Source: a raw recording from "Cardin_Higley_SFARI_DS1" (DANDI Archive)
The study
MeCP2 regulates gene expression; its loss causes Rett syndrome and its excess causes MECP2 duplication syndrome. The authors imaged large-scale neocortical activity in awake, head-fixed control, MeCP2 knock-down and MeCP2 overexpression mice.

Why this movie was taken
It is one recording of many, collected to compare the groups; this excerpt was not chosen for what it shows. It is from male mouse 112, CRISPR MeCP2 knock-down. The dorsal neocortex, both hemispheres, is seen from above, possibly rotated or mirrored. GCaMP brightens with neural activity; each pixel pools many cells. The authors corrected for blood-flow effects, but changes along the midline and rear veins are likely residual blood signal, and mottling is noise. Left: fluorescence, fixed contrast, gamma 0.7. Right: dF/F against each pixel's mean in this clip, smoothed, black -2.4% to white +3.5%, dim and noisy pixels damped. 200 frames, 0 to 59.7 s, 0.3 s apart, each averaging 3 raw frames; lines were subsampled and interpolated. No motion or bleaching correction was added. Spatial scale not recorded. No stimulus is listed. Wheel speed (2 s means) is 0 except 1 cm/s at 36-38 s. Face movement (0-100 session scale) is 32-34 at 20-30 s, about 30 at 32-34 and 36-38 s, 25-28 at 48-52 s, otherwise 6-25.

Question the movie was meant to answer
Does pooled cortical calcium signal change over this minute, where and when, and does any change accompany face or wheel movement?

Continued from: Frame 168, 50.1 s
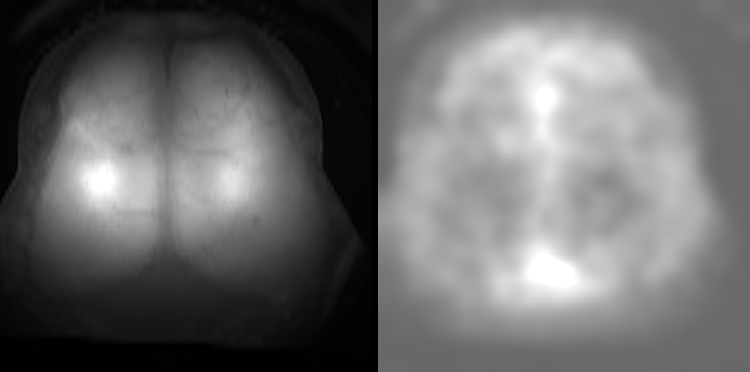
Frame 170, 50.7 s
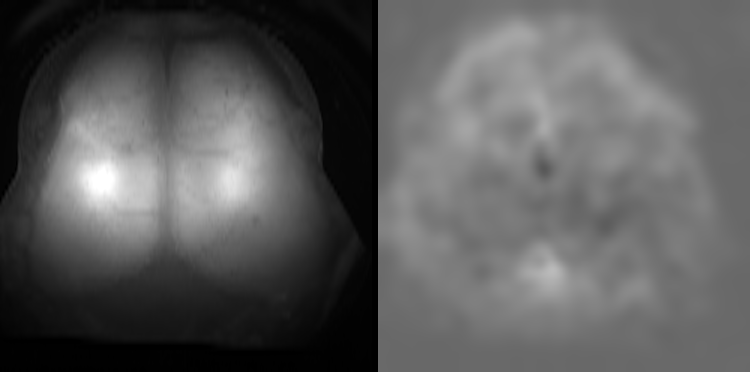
The cortex loses about half of its broad rise within 0.3 s and most of it within 0.6 s, although face movement stays at 25-28 and the wheel is still, so averaged movement does not explain when the rise ends. By 50.4 s both hemispheres average 0.8% above their means, with frontal cortex still highest at about 1.4%. By 50.7 s central and posterior areas are near their means, while a frontal arc and parts of the lateral rim stay raised by up to 1% on both sides.

Shared thalamic or neuromodulatory excitation may have lapsed, letting calcium extrusion dim GCaMP, but a sustained arousal response now looks less likely. The brightness behind cortex fades over the same interval, so scattered cortical light or an optical or correction error probably contributes to the signal there, and may have inflated the peak. The remaining arc could be frontal motor activity or an error at the edge of the brain.

The rear confluence stays at the display limit at 50.4 s and fades mostly afterward, lagging the cortex, which supports a partly separate vascular source.

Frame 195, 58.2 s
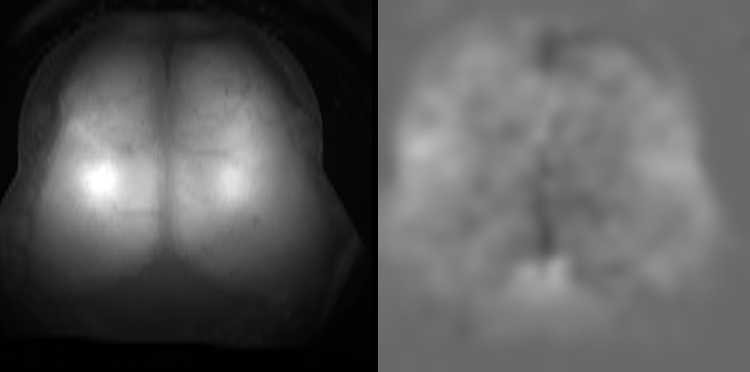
The cortex settles after its broad rise, then recruits frontal and lateral areas twice more while the wheel is still and face movement is low. The lateral and posterior cortex of one hemisphere dips at 51.0-51.3 s, most cortex is patchily near its mean at 51.9 s, and paired frontolateral areas dip by 53.1 s. From 54.0 to 54.6 s both hemispheres are raised by about 0.8%, increasingly in frontolateral cortex of one hemisphere. That side stays up alone until 55.5 s and has faded by 55.8 s, so the two hemispheres can uncouple here.

At 56.1 s an oblique band runs from medial frontal into frontolateral cortex of the opposite hemisphere. At 57.0 s paired medial frontal and lateral, probably sensorimotor, patches stand out while posterior cortex is at or below its mean. By 58.2 s the frontal patches have blended into a weaker, wider rise, and the lateral pair remains. Callosal or thalamic loops probably recruit these areas together. Because dim posterior cortex stays low at 57.0 s, added light cannot explain this pattern.

The rear confluence, dark-edged at 57.0 s, is brightest at 57.6-57.9 s and still spills behind cortex at 58.2 s, so blood or optical error may inflate that later rise.

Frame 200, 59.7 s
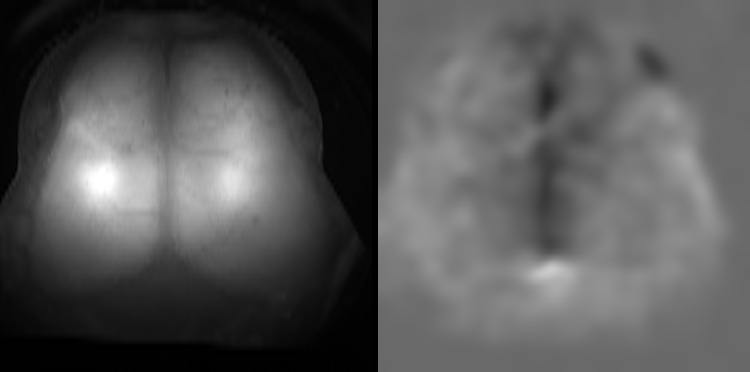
The cortex extends its last recruitment into frontal areas, then loses it from the middle outward. At 58.5 s frontal cortex is raised on both sides, more in one hemisphere. By 58.8 s this is weaker, and by 59.1 s central and medial areas, including a pair of patches flanking the midline, are below their means. Shared callosal or thalamic excitation has probably lapsed there. Lateral and posterior cortex recovers to mildly above its mean by 59.7 s, while medial cortex lags.

The anterior midline goes from bright to darkest as the rear confluence stays bright, so blood signal, not one uniform error, probably shapes the medial dimming. A dark spot at one frontolateral edge is probably a local optical or correction error.

The wheel is still and face movement low. Across the minute, pooled activity changed repeatedly in brief, mostly bilateral events; only the 36 s burst coincided with wheel movement, and face movement predicted little. One animal cannot tie this to MeCP2 knock-down.

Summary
Thalamic, callosal and long-range cortical connections link areas of the dorsal cortex, and when neurons fire together calcium enters and GCaMP brightens. In this mostly still mouse, pooled activity rose and fell in brief, mostly bilateral events. Frontal and lateral, probably motor and sensorimotor, areas led at 1.5, 44-46, 54.6 and 57.0 s, and stood out within a broader rise at 13.5 s. Posteromedial, probably retrosplenial, cortex brightened sharply at 8.1 s, and by 8.7 s mainly a vessel-shaped remnant was left. Broad dips came near 6.6, 9.0, 15.6, 19.8, 21.3, 32.7 and 41.4 s, deepest at 19.8 and 21.3 s (about -1.5%), perhaps as shared excitation lapsed. Central and posterior cortex rose above frontolateral areas at 27.0-28.8 and 35.7 s; central cortex then led the strongest burst, at 36.0-36.6 s (about +2.3% across cortex). A broad rise peaked at 50.1 s and was mostly gone by 50.7 s. Midline and rear venous changes probably mix residual blood signal with correction error. The brain showed no measurable sideways shift, but movement in depth cannot be excluded, and signal beyond cortex rose and fell with it, as scattered light or illumination change would. Neither broad rises nor dips can therefore be read purely as firing.

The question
The movie answers it partly. Pooled signal clearly changes, repeatedly and with regional patterns: posteromedial at 8.1 s, central-posterior at 27.3 s, paired central patches at 36.3-36.6 s and frontal-lateral at 44-46 s. Only the 36 s burst falls in the 2 s average with wheel movement, so the match is suggestive but rests on one bout, and which came first is unresolved. In another recording of this mouse, running onset brought a similar central pattern in a larger rise that lasted about 10 s, which supports a link. Face movement predicts little (correlation with mean cortical signal about 0.1): 20-27 s of high values included the deepest dip, although cortex stayed raised at 27-30 s; 32-34 s spans a dip and a rebound; and strong events at 8.1 and 13.5 s came with a quieter face. The 50.1 s rise ended while face movement continued. Residual blood or optical error limits confidence, and one animal cannot show an effect of MeCP2 knock-down.

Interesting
1. The cortex seems to alternate between frontal-lateral (1.5, 44-46, 54.6, 57.0 s) and central-posterior (8.1, 27.3, 28.8, 36.3 s) recruitment. These could be two competing networks. I am fairly sure the contrast recurs, less sure of its cause: it explains only about 8% of cortical variance beside a shared rise and fall. A resting stretch of one control mouse shows a similar contrast, so it is unlikely to be specific to knock-down. Cluster whole sessions and compare a calcium-independent channel.

2. Paired central patches, probably limb somatosensory or parietal cortex, switched their stronger side between 36.3 and 36.6 s. This could reflect alternating limb feedback or staggered callosal drive. I am fairly sure of the switch, but it happened once. Align many bouts to paw video and unsubsampled wheel data, then silence one hemisphere.

3. Posteromedial cortex burst at 8.1 s in a still mouse, and frontal and lateral areas fell before it. It could be a retrosplenial event linked to hippocampal ripples, but awake ripples bring mixed responses there: glutamate input rises while voltage mostly falls (PMC9876570). Confidence is low, and vessels overlap the strip. Record hippocampal field potentials while imaging calcium and blood volume.

